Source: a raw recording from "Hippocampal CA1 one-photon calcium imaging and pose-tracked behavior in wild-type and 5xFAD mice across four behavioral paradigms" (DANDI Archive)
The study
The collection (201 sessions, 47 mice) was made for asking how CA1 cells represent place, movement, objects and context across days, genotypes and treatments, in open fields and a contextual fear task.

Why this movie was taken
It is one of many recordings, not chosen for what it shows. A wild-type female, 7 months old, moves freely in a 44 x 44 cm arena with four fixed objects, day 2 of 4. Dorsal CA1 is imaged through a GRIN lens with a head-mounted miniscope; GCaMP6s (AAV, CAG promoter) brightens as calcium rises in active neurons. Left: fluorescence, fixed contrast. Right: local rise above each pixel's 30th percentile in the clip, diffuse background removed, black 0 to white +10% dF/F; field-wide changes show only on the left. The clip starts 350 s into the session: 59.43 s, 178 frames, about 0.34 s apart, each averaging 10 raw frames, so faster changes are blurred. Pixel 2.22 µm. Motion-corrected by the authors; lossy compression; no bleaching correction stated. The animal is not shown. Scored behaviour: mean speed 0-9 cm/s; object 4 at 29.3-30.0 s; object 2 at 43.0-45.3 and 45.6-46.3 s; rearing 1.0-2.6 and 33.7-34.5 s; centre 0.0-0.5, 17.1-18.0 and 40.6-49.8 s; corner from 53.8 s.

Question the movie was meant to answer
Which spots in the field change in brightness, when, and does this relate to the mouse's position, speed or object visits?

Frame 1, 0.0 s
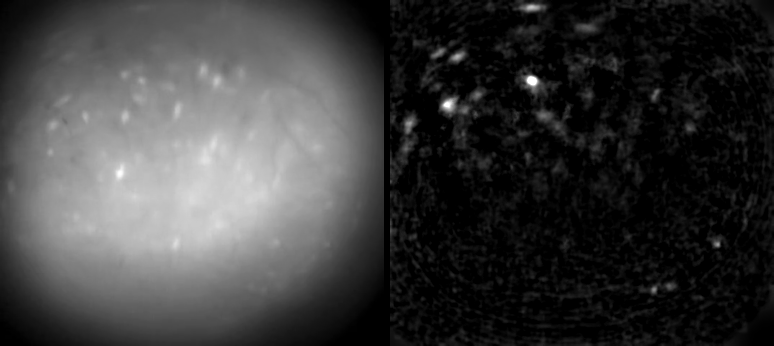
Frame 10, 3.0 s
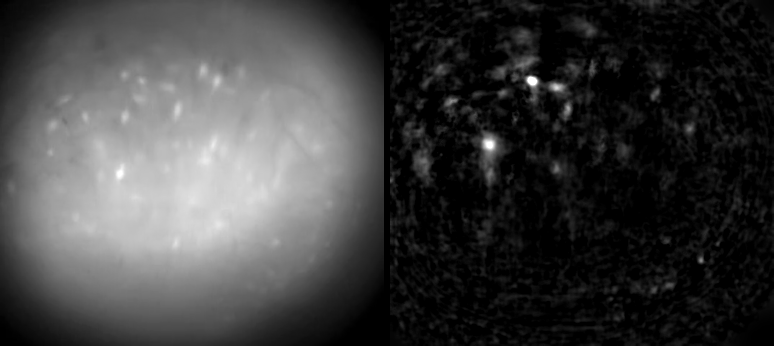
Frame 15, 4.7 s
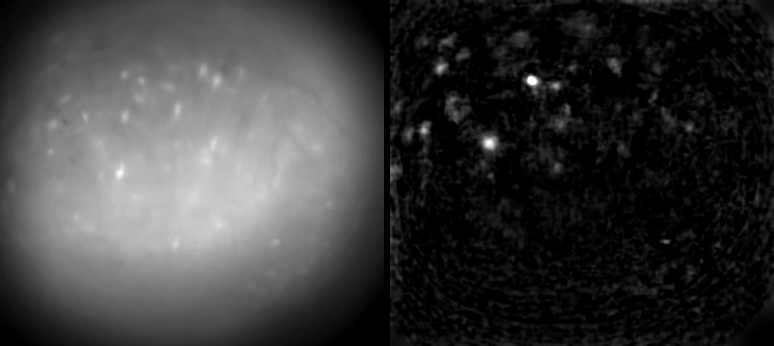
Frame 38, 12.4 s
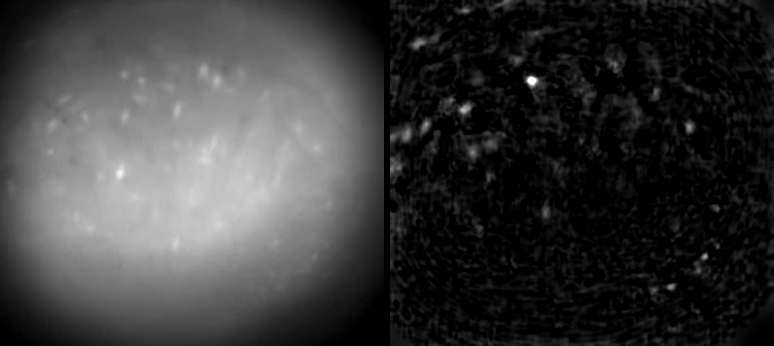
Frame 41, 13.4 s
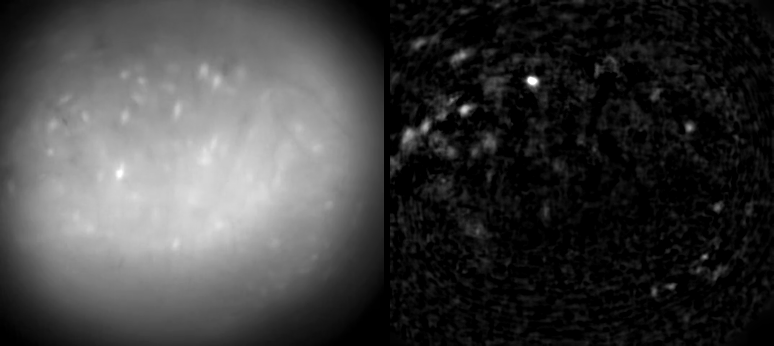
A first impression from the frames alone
A cell active through one near-standstill bout is silent in the next, so stillness alone does not drive it. Frames: this soma stays saturated for about 12 s while the mouse is almost still. It weakens from about 13 s as running begins and is a faint dot at 25-27 s. During the final stop (about 54-59 s, roughly 1 cm/s) no rise is visible at its position, although other somata remain detectable there. The two stops therefore act as a small internal control that the notes did not use. Established knowledge: some CA1 cells keep coding location during immobility. Inference: a cell tied to the first resting place, or to that particular pause, fits better than a general immobility cell or an interneuron that prefers stillness. The decline over more than 10 s is also much slower than GCaMP6s decay, so firing or resting calcium probably ran down gradually. Only two stops are compared, and run-down of a stressed cell is possible.

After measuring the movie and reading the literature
One brain cell glows in one pause only
One hippocampal neuron stayed bright while a mouse barely moved, faded over about 20 seconds after it ran off, and stayed dark for the last 20 seconds, moving or paused; other neurons did the same about as often as chance predicts, so this looks ordinary.

Does a hippocampal neuron that glows while a mouse rests care about resting, or about this rest? The first reader saw one CA1 soma bright through an early pause and dark in the last, and inferred that stillness alone does not drive it.

What would decide this is missing from the clip: tracked position, a return to the first resting place, and the same cell in the rest of the session. What follows concerns one cell of 80 and two slow periods.

The observation holds. The right panel is clipped at this soma for 13-15 s, so I measured the unclipped fluorescence against its surround. The cell holds about 20% above baseline, sagging slightly, until 11.3-11.7 s, then fades with a time constant of about 10 s. Fading starts about when speed jumps to 9 cm/s, though it is steepest at 14-18 s. In the final stop the cell is indistinguishable from zero while others are visible. Stable registration and the steady contrast of other spots argue against drift, focus loss or bleaching, and averaging over 0.34 s cannot make a 10 s fade.

The 'internal control' is weaker than it looked. The mouse moves at 2-3 cm/s and rears in the first six seconds, with the cell already bright; the final stop lasts about 3.5 s; and the cell is silent in every window from 40 s on, moving or not. So slow movement was not sufficient on one short occasion. That the cell marks its first resting place does not follow.

Nine of 80 cells were active at the first stop and silent at the second, against about 7.6 expected by shuffling; six threshold choices give no significant excess, the strictest reaching p = 0.10. Day 1 and another mouse also show none. Its relation to speed is unremarkable (p = 0.23). Eleven of 75 measurable cells, itself included, fade as slowly or slower.

Some results lean the other way. The two stops resemble each other slightly more than distant windows usually do, which hints at a shared resting signal in other cells. All 14 cells active just before the run had dropped within about six seconds, which may be turnover at run onset or merely the consequence of choosing active cells.

On day 1 this soma cannot be separated from close neighbours. Place-related firing during immobility is established in CA1 (PMC13400744), and nothing general is left as new. The record does not report this cell, and no source paper was found.

I infer an ordinary long activity bout of one sparsely active cell, possibly place-related. Its cause, and whether the fade is slow clearance or dwindling spikes, are untested.

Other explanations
1. Place-related firing at the first resting place (first reader's preference), about 30%, part of the best explanation. For: fade begins about when the mouse leaves; such firing is known (PMC13400744). Against: one bout, no coordinates, no identifiable return; published in-field firing is lower at rest than in running.
2. General immobility cell or interneuron preferring stillness, about 7%. For: plateau at low speed ending near run onset. Against: no response in the final stop; already bright at 2-3 cm/s. Not excluded: that stop lasts 3.5 s.
3. Run-down, stress or an indicator-overloaded cell, about 12%. For: tau about 10 s, slight sag, no activity from 40 s to the end. Against: nearly flat for over 11 s, then a break; 11 of 75 cells fade as slowly. Needs the full session.
4. Focus, drift, bleaching, background or processing artefact, about 3%. Averaging 10 frames (0.34 s) cannot make a 10 s fade. Clipping does create the saturated look and the apparent weakening only after 13-15 s. The right panel's 30th-percentile baseline could hide weak activity, but the left panel also reads zero. Neuropil was removed by annulus and template, not by full demixing.
5. Something else (elapsed time, rearing, head direction), about 3%. Untestable here.

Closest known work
PMC13400744 (Sartorato et al. 2026, passages opened), the nearest: CA1 place cells in head-fixed mice fire more when held still inside their field than outside, more so in active immobility; in-field firing is lower than in running. Same: a CA1 cell can be active at one resting place and not another. Differs: electrophysiology, imposed stops at many sites, 340 mapped place cells. Left as new: nothing general; only one unmapped calcium bout in a freely moving mouse.
PMC8775446 (passages opened): CA1 miniscope imaging with the same AAV-DJ-CAG-GCaMP6s vector on a circular track, events modelled as fast rise and slow decay. The passages read do not cover immobility or single stops.
PMC8060029 (passages opened): GCaMP6s response to 1-5 spikes; bursts over 5 spikes excluded, so it does not set decay after a long plateau.
PMC11265795 (search result only): aberrant hippocampal calcium microwaves after viral GCaMP; a lead for the run-down rival.
Kay et al. on location coding in immobility is recalled from memory; the search did not return it.

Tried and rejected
- Display clipping as the whole explanation of the plateau: rejected; the left panel is also nearly flat until about 11.5 s.
- Centre/annulus ratio: rejected as main measure, since background rises from about 117 to 145 at 12-15 s and exaggerates the early drop; difference, regression and template traces used.
- Late reactivation at 32-36 s: attributed to a neighbour.
- Finding the cell on day 1: fields register (correlation 0.87, shift 0.4 px), but the spot has only faint, ambiguous signal (right panel up to 82 of 255) amid active spots 3-9 px away. Inconclusive.
- Excess of stop-specific cells: not found in three movies or at six threshold pairs in this one.
- Single field-wide switch-off time: steepest-drop times are spread over the clip; but all 14 cells active just before the run had dropped by 15-18 s, so turnover at run onset is neither shown nor excluded.

